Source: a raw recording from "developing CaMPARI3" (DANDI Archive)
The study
CaMPARI is a fluorescent calcium sensor that violet light converts permanently from green to red while calcium is high. Its fluorescence also dims reversibly on binding calcium, opposite in sign to GCaMP. Candidate variants were expressed in mice with viral vectors and compared by two-photon imaging of living visual cortex.

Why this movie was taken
It is one of many recordings made to compare variants. Mouse phpV18-3 (P60) expresses CaMPARI1 variant 18 after retro-orbital injection of a PHP.N-capsid virus. Imaging was at 950 nm, 80 µm deep by the recording's name, during visual stimulation whose type and timing are not stored. Left: fluorescence, fixed contrast. Right: same area, fall below each pixel's 85th percentile in this clip, in units of estimated noise (1 black, 11 white), so dimming appears white. The clip covers 0 to 59.6 s in 150 frames, about 0.4 s apart, each averaging 12 raw frames, with smoothing. It is a 172x172 px crop of a 512x512 field, enlarged 2-fold; scale unknown. Place and time were chosen using the authors' traces, so it is not a random sample. Motion and bleaching are uncorrected; noise mottle, tissue movement, bleaching, stray light or vessel shadows can also appear.

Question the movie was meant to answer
Does the sensor's fluorescence change during the recording, where and when, and does any change look like local calcium activity or an artefact?

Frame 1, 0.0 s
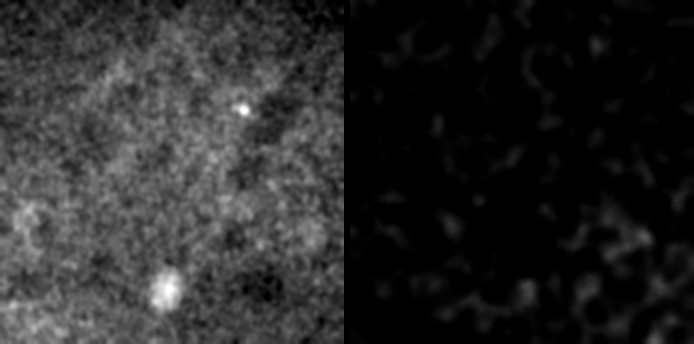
The tissue is superficial visual cortex in a living mouse. At 80 µm deep it is probably layer 1 or its border with layer 2, where apical dendrites and incoming axons weave a dense neuropil among scattered cell bodies. CaMPARI joins a green fluorescent protein to calmodulin and a calmodulin-binding peptide. When spikes or dendritic events open calcium channels, calcium-loaded calmodulin grips the peptide and dims the fluorophore; pumps and buffers then clear the calcium and brightness returns. The visual stimulus should test whether variant 18 reports such calcium rises by this reversible dimming, without needing photoconversion.

The neuropil now glows diffusely, as expected for an indicator filling countless unresolved processes. One compact rounded body stands out, probably a strongly expressing soma; the small bright point could be a process, a bouton or autofluorescent lipofuscin. Darker patches are probably vessels or unlabelled cells.

Most of the tissue sits close to its own bright level, so there is no sign of a widespread calcium rise. The faint, patchy deficits, strongest toward the lower right, follow no cell outline and could be noise or slight displacement. A local event would have to dim a defined cell or neuropil patch over successive frames, then recover.

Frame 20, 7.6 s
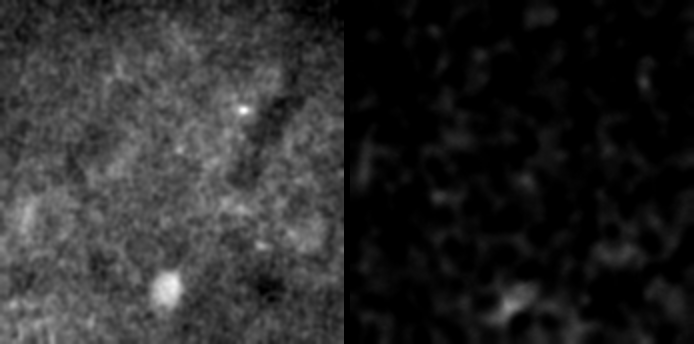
The bright soma may be starting to take up calcium, but most of its loss is shared with the tissue around it. Its sensor was near its brightest at 2.4 s, dimmed at 4.0 s, partly recovered at 5.2 s and dimmed again at 6.4 and 7.6 s. Spikes opening somatic calcium channels could produce this, with calcium-bound calmodulin dimming the CaMPARI pool.

The neuropil across the whole field also dips at about 4.0 and 6.4 s and recovers in between. The soma falls roughly in proportion to its greater brightness, as anything dimming the whole field would make it do. Synchronous neuropil calcium, blood absorbing more light or a fluctuation in excitation could each do this. Tissue movement is less likely, since the soma, the bright point and the dark, probably vascular band keep their positions.

At 7.6 s the strongest deficit lies on the lower part of the soma and its margin, so the cell does not dim evenly. The earlier patches away from the soma have not persisted, consistent with noise. A loss across the whole soma that outlasts the neuropil's dip would favour calcium.

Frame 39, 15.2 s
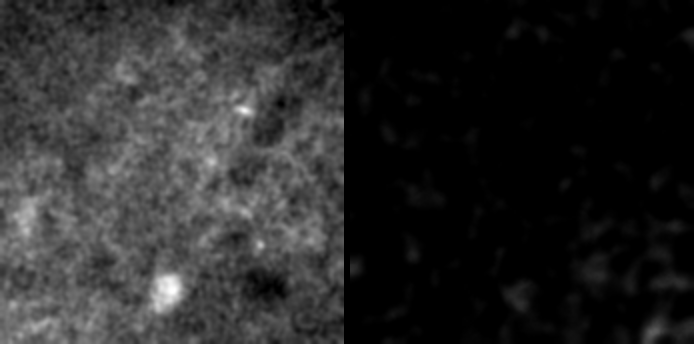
The bright soma has returned close to its usual fluorescence, so whatever dimmed it was reversible within a few seconds. Its deficit was still clear but uneven at 8.8 s, weaker at 10.0 s and nearly gone by 11.2 s. Only a faint, fluctuating remainder followed, no greater than the surrounding flicker. Recovery argues against bleaching and would fit calcium being pumped out and released from the sensor's calmodulin. However, much of the earlier loss was shared with the neuropil, and it was patchy within the cell, whereas calcium rising throughout the cytoplasm should dim it more evenly.

The neuropil shows only weak, field-wide dips, near 10.0, 12.0 and 14.0 s, each gone within about a second. The tissue itself holds still: the soma, bright point and dark, probably vascular band keep their positions, and the fine processes come and go only as far as photon noise would make them. A shared change in neuropil calcium, blood absorption or excitation therefore explains these dips better than movement. With no stimulus times, none can be called a visual response.

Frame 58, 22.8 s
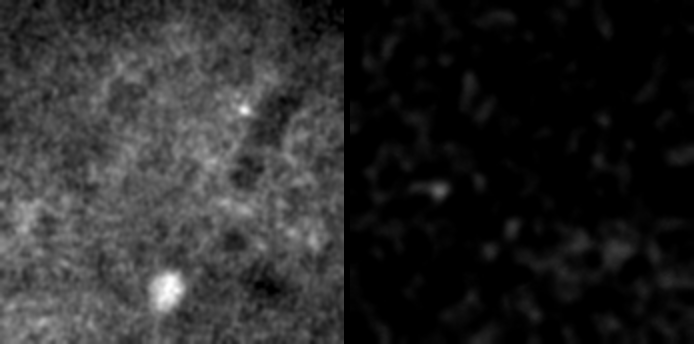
The bright soma holds at or slightly above its usual fluorescence, so CaMPARI reports no calcium rise there. It is brightest from 19.2 to 20.8 s and stays high at 21.6 to 22.8 s while the neuropil around it dips a little, so the two are not rigidly coupled.

The neuropil dips weakly across the whole field at about 17.6 s, is almost fully back from 18.4 to 20.4 s, then dips again at 21.6 and 22.8 s. Synchronous input to many dendrites and axons could do this, as could a small change in blood absorption or excitation. Movement is not needed: the bright point, the dark, probably vascular band and the soma stay where they were, and the flicker of fine processes is no more than noise.

One compact neuropil spot dims from 22.0 s and stands out by 22.8 s, perhaps a dendritic segment or a cluster of boutons taking up calcium. Isolated specks nearly as strong have already appeared elsewhere, so it could equally be noise unless it persists.

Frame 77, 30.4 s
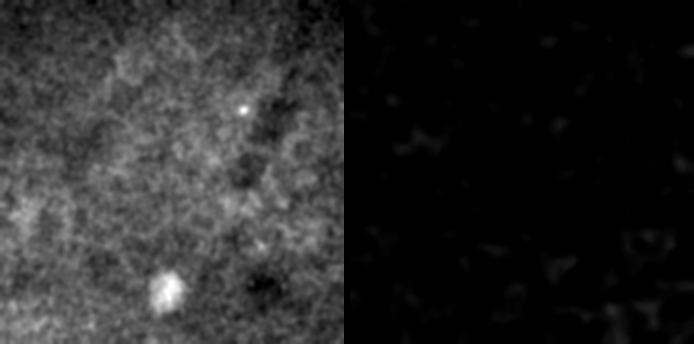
The bright soma may be undergoing a second modest calcium rise. CaMPARI loses some fluorescence there at 24.0 s, stays dimmer through 28.0 s, and regains it between 29.2 and 30.4 s. At 25.2 s the surrounding neuropil is almost at rest while the soma's deficit remains, so a field-wide fall cannot explain it all. A spike burst followed by calcium clearance could give this several-second course.

The loss is weak and uneven over the cell, and only slightly larger than the fluctuations of equally sized patches of neuropil. At 24.0, 26.4 and 28.0 s it spills past the cell margin, at 26.4 s as an oblique band beside the soma. The cell and the dark, probably vascular band do not change position, so movement gives it little support as an artefact.

The neuropil dips broadly at 26.4 and 28.0 s and is largely back by 29.2 s, which accounts for part of the soma's fall at those times. The compact spot of 22.8 s faded over about two seconds and was gone by 24.4 s, too brief and isolated to separate from noise.

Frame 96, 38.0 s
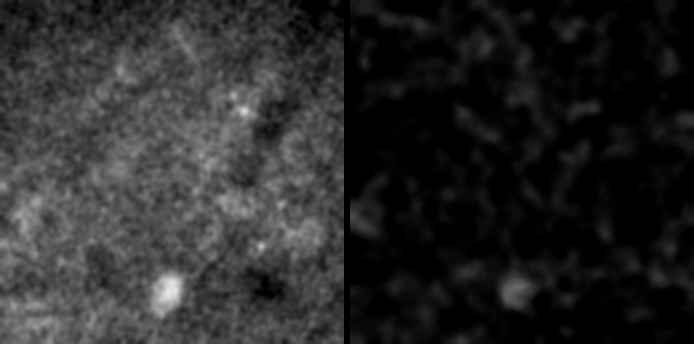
The bright soma now shows a cell-shaped dimming that its surroundings do not share at first, the pattern a local calcium rise should give. CaMPARI there was near its bright level at 31.6 s, lost a little at 32.8 s, partly during a field-wide dip, and was back by 35.6 s. A new deficit appeared at 36.8 s, while the adjacent neuropil stayed at its usual brightness through 37.6 s, and by 38.0 s it covered the cell. Spikes admitting calcium over a second or two could build such a loss.

The evidence is still modest. The fall at 36.8 to 37.6 s, about 10 to 15% of the soma's signal above its surroundings, is no deeper than the cell's earlier dips, and at 38.0 s the neuropil begins a shallow dip of its own. The tissue has not measurably moved: the bright point and the dark, probably vascular band are still within their usual jitter, and the thin process away from the soma is a steady structure that noise makes more or less visible. Persistence after the neuropil recovers would strengthen the case for calcium.

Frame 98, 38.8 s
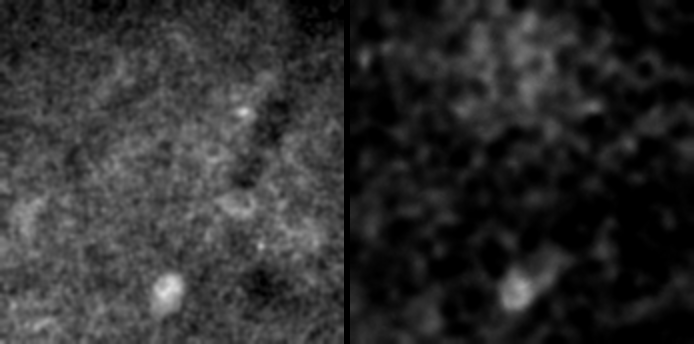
The bright soma is probably taking up calcium, in the strongest response so far. Its CaMPARI deficit deepens stepwise from 38.0 through 38.4 to 38.8 s and now fills the cell body. The soma's raw fluorescence is about 8% below usual and the adjacent neuropil's only about 2%; relative to its surroundings the cell has lost about a quarter of its signal. The centre of the cell falls most, as calcium spreading through the cytoplasm should cause and as a sideways slip of a bright edge would not. The size suits the sensor: in other visual cortex recordings CaMPARI1 neurons dimmed by a median of about 10% during gratings (PMC9871923).

By 38.8 s a weaker loss runs obliquely from the soma's edge, recalling the band at 26.4 s. It lies alongside a fine process, probably a dendrite, that leaves the soma in the same direction, but the process itself dims little, so spikes invading that dendrite are not shown.

A separate, broad dimming builds in the neuropil far from the soma over the same 0.8 s, and the bright point and dark, probably vascular band begin to shift, by less than a twentieth of the soma's width. An axial shift could still dim the soma.

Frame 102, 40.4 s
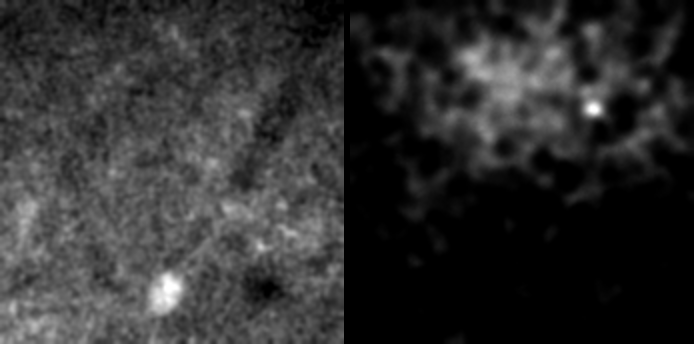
The bright soma regains its fluorescence in little more than a second, about 0.8 s later than the neuropil next to it. That neuropil is back by 39.2 s, when the soma is still about 5% down, so the cell's loss was not simply shared. Its deficit fades through 39.6 and 40.0 s, and by 40.4 s both soma and adjacent neuropil are as bright as at any time before. Calcium clearance would restore the cell in this way.

The tissue is shifting at the same time, however. The bright point and dark, probably vascular band move steadily toward the soma's side, by nearly a tenth of the soma's width at 40.4 s, while the soma moves less. A small axial shift could therefore have helped to dim the soma and then brighten it. Its probable dendrite is no clearer than noise allows.

The neuropil farther away dims increasingly from 40.0 s. The bright point loses much of its contrast even where it has moved to, so displacement does not explain all of its fading. A loss spanning half the field while the other half brightens suggests deformation, tilt or a moving shadow more than synchronous neuropil calcium, which remains possible.

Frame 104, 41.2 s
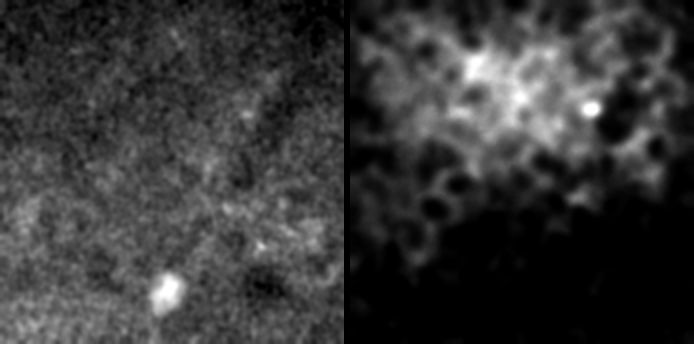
The neuropil away from the soma keeps losing fluorescence at each step from 40.4 through 40.8 to 41.2 s, when it is about a tenth below its earlier raw level, and the loss spreads toward the soma's half of the field without reaching the cell. CaMPARI would give this if many axons and dendrites took up calcium together, but the tissue is deforming as it dims. The bright point and dark, probably vascular band move toward the soma's side while tissue on the other flank of the dim region moves the opposite way, so structures spread apart around it.

A vessel widening above could both push tissue aside and shade it: in mouse cortex vessel dilation lowers even calcium-insensitive GFP fluorescence and displaces nearby cells (PMC12119086). Local bulging or tilt of the tissue could also do it. Rounded gaps and much of the dark band show little deficit, as expected wherever there is little fluorescence to lose, so the lacy pattern does not prove calcium.

The soma stays at the top of its earlier range, and the neuropil beside it is brighter than usual, so the cell shows no sign of firing. One half gaining while the other loses favours a tilt or a moving shadow.

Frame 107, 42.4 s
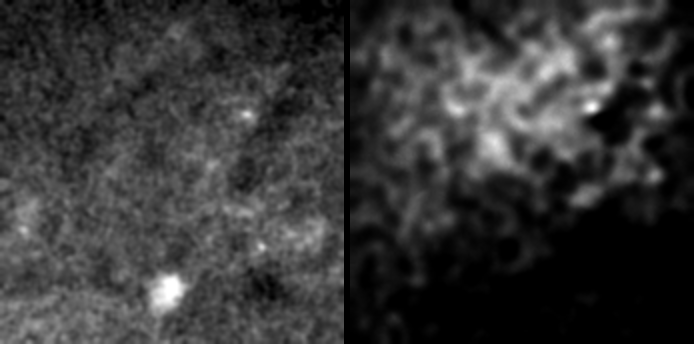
The distant neuropil has stopped losing fluorescence and regains a little of it, while the soma is brighter than usual, with no sign of a calcium rise. The neuropil deficit is about level from 41.2 to 41.6 s, then weakens and breaks up slightly by 42.4 s, although most remains. Pumps clearing calcium from many axons and dendrites could restore CaMPARI gradually in this way.

The deformation, however, peaks just then. By 42.0 to 42.4 s the dark, probably vascular band has moved about a tenth of the soma's width and the bright point rather more, and both stay there, so the slight recovery does not come from tissue returning to where it was. The point also regains much of the contrast it lost at 40.8 s, and its remaining deficit sits where it used to lie, as displacement would leave. Loss and displacement thus began together and now level off together, which ties the dim state to a mechanical or vascular change more closely than to calcium. The larger structures stay recognisable through the shift, so the focal plane has not moved far; an elongated spared strip within the dim neuropil could be displaced texture or noise.

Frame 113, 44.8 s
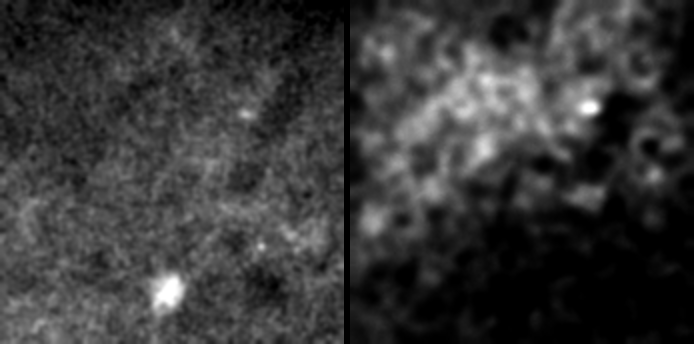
The bright soma brightens steadily while the neuropil far from it stays dim. Its signal above its surroundings climbs through 43.6 and 44.4 s and by 44.8 s is about a quarter above its usual level, most of the gain lying in the centre of the cell. CaMPARI would brighten if resting calcium fell, but a slight axial shift bringing the cell's widest part into focus is simpler, since the deformed tissue nearby remains displaced. In other cortex recordings vessel-driven deformation can raise a cell's fluorescence in this way (PMC12119086).

The distant neuropil does not complete its recovery. Its deficit weakens slightly to about 44.0 s and strengthens again by 44.8 s, but a fainter dip crosses the soma's half at the same moment, so this wobble is shared by the whole field rather than renewed input to one region. Continuing calcium entry could hold many axons and dendrites dim for these five seconds, but a sustained shift or shading would also last.

One neuropil patch keeps its deficit throughout, narrowing to a short rod. No process is resolved beneath it, and its loss hardly exceeds that around it.

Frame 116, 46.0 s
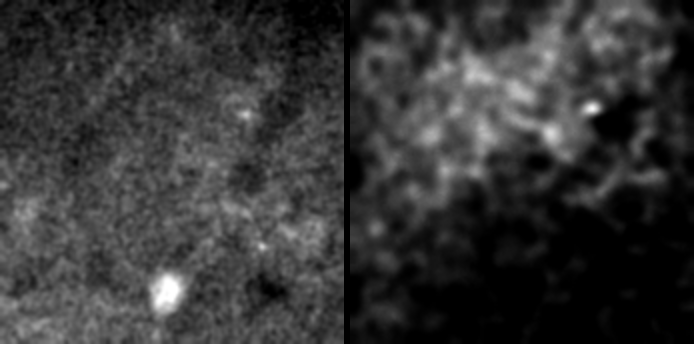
The neuropil away from the soma remains dim and eases only slightly from 45.2 to 46.0 s, while the soma stays clearly brighter than usual, about a fifth above its typical signal, with no sign of calcium entry. The two halves of the field are therefore still changed in opposite directions, which a calcium rise confined to the neuropil would not explain by itself.

As the broad loss thins, threadlike deficits emerge: a curved strand within the neuropil by 45.6 s, and a wedge-shaped patch near the dark, probably vascular band that becomes a branching line. Calcium lingering in individual dendrites or axons could produce such shapes. Beside the band, though, the tissue has been displaced, and structures that no longer lie where they did would leave the same trace; smoothed noise can also look threadlike.

The bright point and the band keep most of their displacement and no further shift is evident. The rod-like patch seen at 44.8 s loses its distinct outline although the loss there persists, weakening the case for one active dendritic segment. A lasting deformation, with or without shading from above, still explains this better than calcium clearance.

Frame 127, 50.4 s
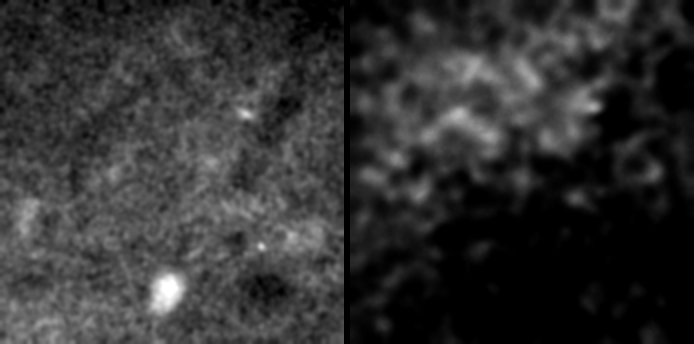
The distant neuropil stays dim until about 48.0 s and then regains some fluorescence unevenly, while the soma holds above its usual brightness with no sign of calcium entry. The soma loses part of its gain at 47.6 to 49.2 s, beginning with a faint dip across the whole field, and is bright again by 50.4 s. The neuropil deficit thins from 48.8 s, and by 50.4 s its margin has drawn back from the soma, leaving a patchy remnant. Slow calcium clearance from many axons and dendrites could do this, but the loss has now lasted over 10 s, so a lasting deformation or shading remains likelier than one brief, synchronous response.

The displacement is relaxing slowly too: the bright point and the dark, probably vascular band have moved back by roughly a quarter from their extreme positions. Loss and displacement therefore decline together, slowly and incompletely, as a vessel or tissue settling back would produce.

The local patterns do not behave like individual active processes. An oblique strand of deficit at 47.6 and 48.0 s largely breaks up by 48.8 s, and an arch emerges elsewhere by 50.4 s. A deficit persists along one edge of the bright point, as its displacement would produce.

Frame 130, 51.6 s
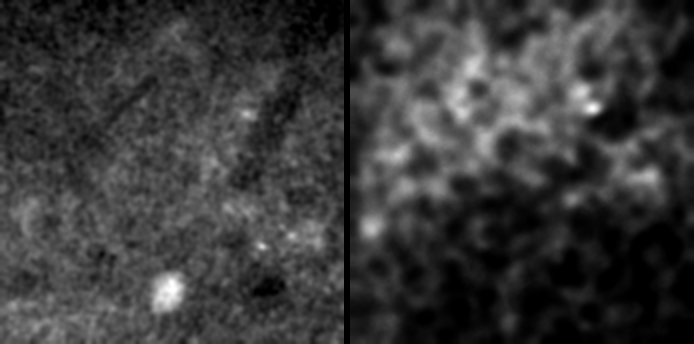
The distant neuropil loses fluorescence again, but this time the whole field does. Its CaMPARI deficit changes little to 50.8 s, then deepens at 51.2 and 51.6 s while a fainter, lacy loss appears throughout the soma's half. The soma gives up part of its extra brightness, about in proportion to the neuropil beside it, so it shows no clear sign of firing. Calcium rising together in many axons and dendrites could dim everything at once, and so could more blood in the light path or a dip in excitation. The lasting regional loss and this brief shared dip need not have the same cause.

The tissue keeps the displacement it already had, with no new jump as the field dims. A thin, dark oblique line, perhaps a capillary, stands out in the distant neuropil by 51.2 s and sharpens by 51.6 s. The same line is present, more faintly against the noise, in frames averaged from before, so it has not come into view from another depth. The bright point dims with the rest of the field, and the deficit at its edge strengthens, consistent with its displaced position. Shared dimming without fresh movement argues against an axial shift as the cause of this particular dip.

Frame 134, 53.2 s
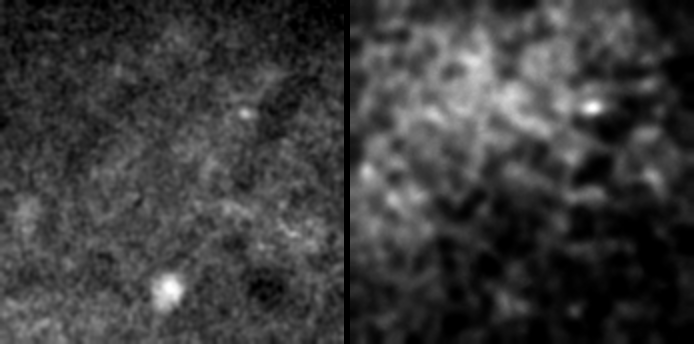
The bright soma loses the extra brightness it has carried since 40.4 s. A weak deficit covers the whole cell by 52.0 s and deepens a little by 53.2 s, when its signal above its surroundings is about a tenth below its usual level. Most of this is the end of an unusually bright state: at 52.0 to 53.2 s the soma is within the range of its earlier dips, its centre near its earlier average, and the neuropil beside it is slightly dim as well. A modest calcium rise is possible, but nothing separates it from the shared fall.

The distant neuropil stays dim for the whole interval. Its deficit eases slightly to 52.4 s, then becomes broader and smoother by 53.2 s, with faint loss reappearing in the soma's half at the same time, so another field-wide dip is riding on the lasting regional loss. The displacement eases only slightly, and the capillary-like line fades by 53.2 s no more than noise allows.

One compact neuropil patch is most strongly dimmed at 52.0 s and blends into its surroundings by 52.8 s. It was already strongly dimmed, no process is resolved there and neighbouring patches rearrange too, so a local calcium transient is not shown.

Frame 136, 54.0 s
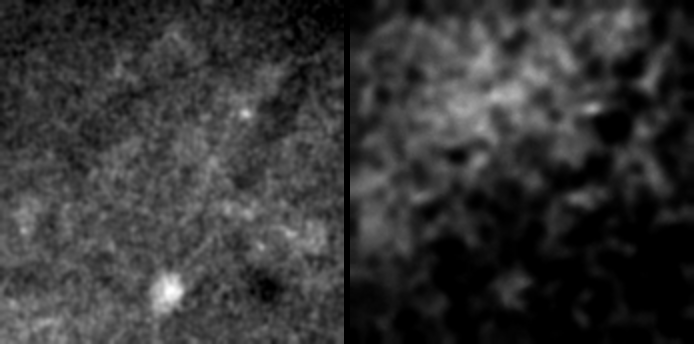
The whole field regains some CaMPARI fluorescence over these 0.8 s. The distant neuropil's deficit weakens stepwise at 53.6 and 54.0 s and draws back from the soma's half, where the faint loss lifts by about as much. Falling calcium in many axons and dendrites could brighten the sensor this way, but so could the end of a brief change in blood absorption or excitation. The bright point and the dark, probably vascular band stay displaced by about the same amount, so this recovery does not need tissue returning to an earlier plane. The apparent sharpening of a thin process beside the soma, probably its dendrite, is within noise.

The soma lags behind its surroundings. A weak deficit still covers most of the cell at 54.0 s, when the neuropil next to it has nearly recovered, although it has begun to lessen since 53.6 s. A small residual calcium rise is possible, but the difference is slight and lasts less than a second here. The loss is no deeper than the soma's earlier fluctuations, so there is no clear sign of firing.

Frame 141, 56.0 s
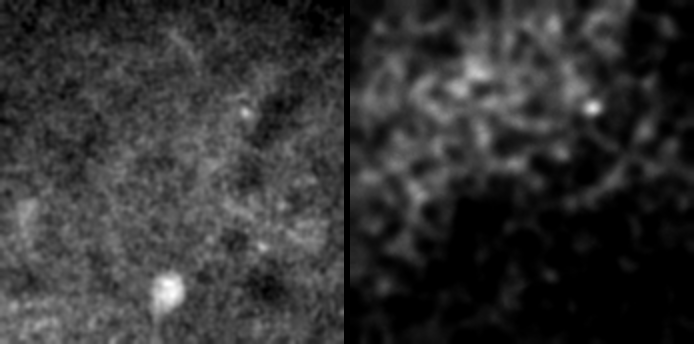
The distant neuropil regains a little more fluorescence and then levels off, and what remains breaks from a smooth loss into a lacy mesh by 55.6 s. The soma's half is nearly clear from 54.8 s, and most of the soma's own deficit lifts with it, leaving the cell close to its usual brightness and with no sign of firing. Calcium clearing unevenly from axons and dendrites could leave such a mesh, but so could displaced fine structure and noise in tissue that is still dimmed.

The small bright point becomes the clearest local candidate: its deficit grows from 55.2 s into a compact spot by 56.0 s. Calcium entering a bouton could dim CaMPARI this way. Followed to where it now lies, however, the point loses only a little brightness, and it still sits away from its early position, so much of the spot marks the place it has left. A looped strand of deficit near the dark, probably vascular band straightens into an oblique line, again beside displaced tissue and without a resolved process.

The regional loss has now lasted about 16 s and follows the lasting displacement, which suits deformation or shading better than calcium.

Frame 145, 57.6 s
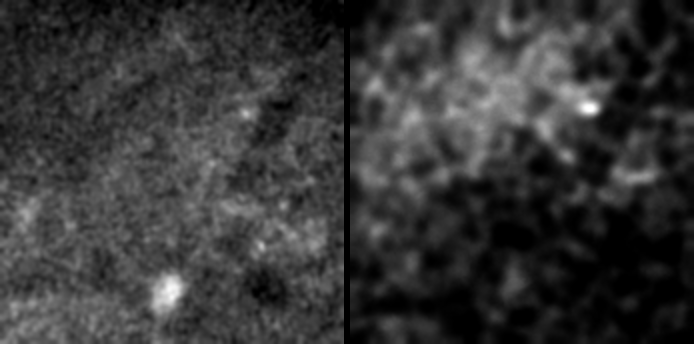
The distant neuropil loses fluorescence once more, again as part of a dip across the whole field. Its lacy deficit fills in from 56.8 s into a smoother, broad loss, and a faint mottled loss returns to the soma's half by 57.2 s. Renewed calcium entry into many axons and dendrites could do this, as could more blood in the light path or a dip in excitation. The slight sideways shifts of the bright point at this time are too small to account for a change over the whole field.

The soma dims with it. By 57.6 s a weak deficit covers nearly the whole cell, but its signal is only slightly below its usual level and the neuropil beside it has fallen too, so there is no clear sign of firing. Its probable dendrite flickers within the noise.

The bright point's deficit eases at 56.4 and 56.8 s, then strengthens and stretches sideways by 57.6 s. It sits toward one side of the still-visible point, which weakens the 56.0 s case for a bouton taking up calcium and favours displacement. The oblique strand near the dark, probably vascular band gives way to a short bar, again without a resolved process.

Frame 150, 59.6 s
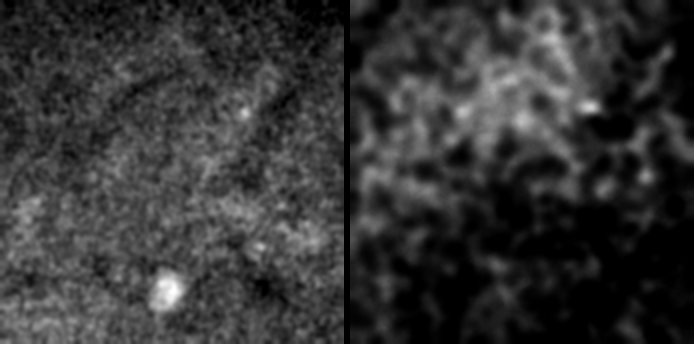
The distant neuropil remains dim to the end of the clip, and the soma stays slightly dim with it. A weak deficit covers nearly the whole cell from 57.6 to 59.6 s with little change, about a tenth of its usual signal above the surroundings and within its earlier range. A small sustained calcium rise is possible, but there is no clear sign of firing.

The neuropil's deficit hardly weakens overall but breaks from a smooth loss into a mesh around rounded, spared gaps. These could be unlabelled cells among calcium-filled processes, but the gaps change shape within a second. The last frame is grainier, which also exaggerates the capillary-like line and other fine detail there. The bright point and dark, probably vascular band remain displaced, though less than at 42.4 s.

CaMPARI fluorescence therefore does change, most persistently in distant neuropil after about 38.4 s. Twenty seconds without full recovery, begun and kept up with a spreading of the tissue, suits deformation with tilt or vascular shading better than a brief calcium response. The soma's dimming at 38.8 s remains the best candidate for calcium: it fills the cell and outlasts the neighbouring dip, but the tissue begins to shift before it ends.

